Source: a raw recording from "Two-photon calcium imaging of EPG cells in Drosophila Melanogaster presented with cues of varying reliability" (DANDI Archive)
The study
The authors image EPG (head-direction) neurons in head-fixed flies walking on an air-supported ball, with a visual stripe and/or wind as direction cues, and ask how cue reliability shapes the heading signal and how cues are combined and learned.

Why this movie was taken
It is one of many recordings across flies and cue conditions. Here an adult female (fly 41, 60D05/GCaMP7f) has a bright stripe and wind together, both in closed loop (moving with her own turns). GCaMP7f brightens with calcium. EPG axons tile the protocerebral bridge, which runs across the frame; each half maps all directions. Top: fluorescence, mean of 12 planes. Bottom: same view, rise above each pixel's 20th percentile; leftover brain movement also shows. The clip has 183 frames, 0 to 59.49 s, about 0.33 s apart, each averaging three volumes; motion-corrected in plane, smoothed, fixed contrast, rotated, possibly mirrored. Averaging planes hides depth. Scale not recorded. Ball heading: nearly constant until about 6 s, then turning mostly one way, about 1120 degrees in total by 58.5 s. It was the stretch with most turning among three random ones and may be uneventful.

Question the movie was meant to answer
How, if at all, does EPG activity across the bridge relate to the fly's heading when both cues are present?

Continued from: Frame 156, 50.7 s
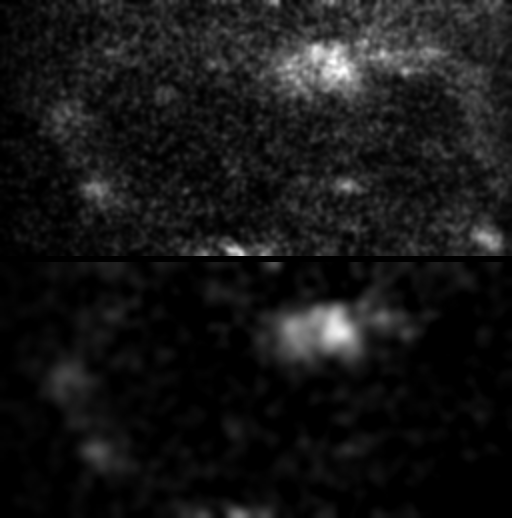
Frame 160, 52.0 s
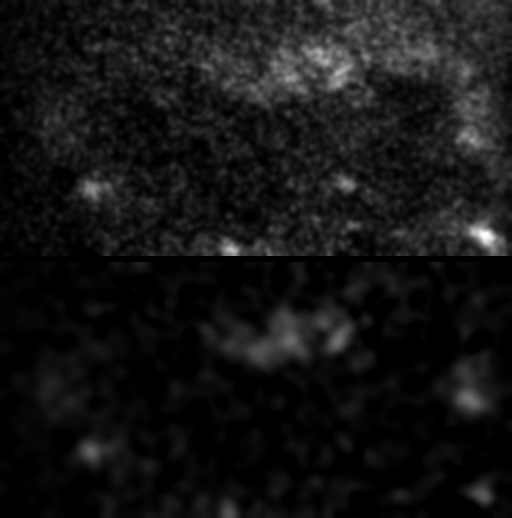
The EPG bump crosses the seam of the heading map a third time, again by handing activity across. From 50.7 to 51.6 s the medial peak of the stronger arm dims steadily, while a patch appears low in its outer arm at 51.3 s and becomes distinct by 52.0 s, with little rise between them. Weak calcium also spreads past the midline, probably into the other half's medial axons, as that half's lateral patch fades and the spot at its end persists.

PEN drive is probably recruiting cells across the seam, as she turns at almost 40 degrees per second, while inhibition and calcium decay quiet those behind. The last crossing was near 30.1 s, so this circuit took about 22 s. Since the recording began the bump has made about three circuits, close to 1085 degrees, while the ball heading has turned about 1030. Tracking is therefore near one-to-one overall, with the bump still some 50 to 60 degrees ahead after its run ahead near 45 s. The bright cell body rises at 52.0 s, again modestly supporting shared tuning with the outer arm.

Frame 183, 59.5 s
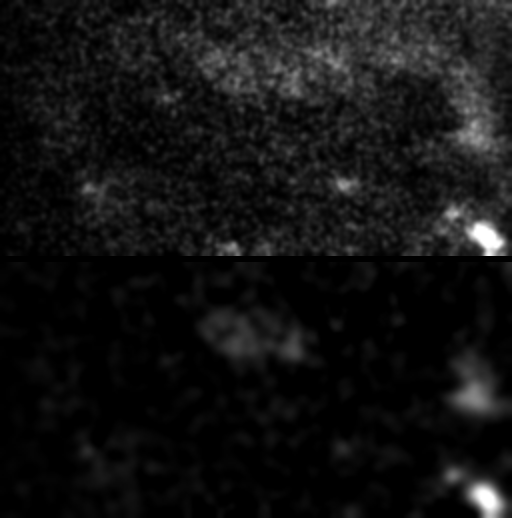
The EPG bump completes its third seam crossing, then lingers just past the seam until the recording ends. From 52.0 to 55.6 s calcium strengthens low in the stronger outer arm and extends a little inward. That half's medial axons go quiet by about 57 s, while the other half's patch shifts off the midline and its far lateral spot fades. A fourth sweep does not clearly develop: by 59.5 s the arm's activity is again mostly low. Her heading makes one last turn of about 60 degrees between 54 and 55.5 s and then stays constant to the last sample at 58.5 s. PEN drive therefore probably ended while recurrent excitation and the cues held the bump.

The bump was some 50 degrees ahead at 52 s. It moves less than she does in that last turn, so by 55.6 s bump and heading agree within about 10 degrees and stay so. Self-motion alone would carry the lead forward, so stripe and wind input may have realigned the bump, although uneven glomeruli could have exaggerated the lead. Over the recording the bump travels about 1115 to 1125 degrees for 1120 degrees of turning. What stripe and wind each contribute remains untested.

The bright cell body rises strongly and stays high while the bump dwells here, and the soma ring follows about two seconds later. This is the best support yet for tuning to this direction, perhaps in two EPG cells with slightly different preferences, though movement in depth is not excluded.

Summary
EPG neurons hold the fly's heading as one bump of activity on the ellipsoid body ring, copied into each half of the bridge. In other work, recurrent excitation and broad inhibition sustain the bump, PEN neurons shift it during turns (PMC5440168), and ring neurons carrying visual and wind input anchor it (PMC9477501). Here, weak calcium stayed around the seam of the map until about 8.5 s, apart from a diffuse rise near 6 to 7.5 s. The bump then travelled inward along the brighter half and outward along the other, the two copies agreeing within about 10 degrees. It crossed the seam near 15.7, 30.1 and 52.0 s, handing activity between the ends of each half rather than sliding back. Travel was uneven, with holds near 20 to 22 s and 35 to 39 s, and small reversals near 25 and 40 s. From 52 s it lingered just past the seam. PEN drive probably caused the advances; PEN and ring neurons were not imaged.

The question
This movie answers largely. The bump stayed near the seam during the stable heading, then followed the ball heading one-to-one: about 1115 to 1125 degrees of bump travel for 1120 of turning, with a spread of about 28 degrees between them. It paused when she paused (30 to 31.5 s, after 55.5 s) and slipped back when she turned back (near 25 and 40 s). No lag is resolvable with heading sampled every 1.5 s. Compare the patches at 14.7, 27.5, 43.5 and 59.5 s, and the wrap-arounds at 15.4 to 17.0, 29.1 to 30.1 and 50.7 to 52.0 s. Tracking was not perfect: the bump led by up to 70 to 90 degrees from about 44 to 50 s and realigned by 55.6 s. Nor can the movie separate stripe, wind and self-motion; in a wind-only recording of the same fly the bump also followed heading closely, so the stripe need not be visible for this.

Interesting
1. The bump steps inward by about 40 to 50 degrees at the same map position in all three circuits (10.8, 22.6, 39.2 s), in both halves and without a matching surge in sampled heading, and it leads heading most just beyond it. This could be preferred positions in the network, cue correction, or uneven sampling of glomeruli. The steps are fairly certain; the cause is not. Align bump phase with finely sampled heading, then compare stripe only, wind only and darkness.

2. Bump strength depends on position: brightest in the outer-middle glomeruli of one half, weak at the seam and throughout the other half. In other work it also rises with turning speed (PMC9729112), but here, once the bump was moving, no such rise remained after allowing for position: it was dim at the seam during the fastest turning (about 30 s) and brightest during slow turning (43 to 46 s). Uneven labelling or imaging depth is likelier. Normalise with a calcium-insensitive fluorophore.

3. The bright cell body and the soma ring beside it are active near the seam and outer arm (0, 20.3, 59.5 s) and dim at 27.5 and 43.5 s. In each circuit the ring peaks about 25 to 50 degrees later than the bright body, suggesting two EPG cells with neighbouring preferred directions. Confidence is moderate: brain shift in plane is negligible and would not give two tunings, but depth was averaged. Examine single planes and trace the cells with photoactivatable GFP.

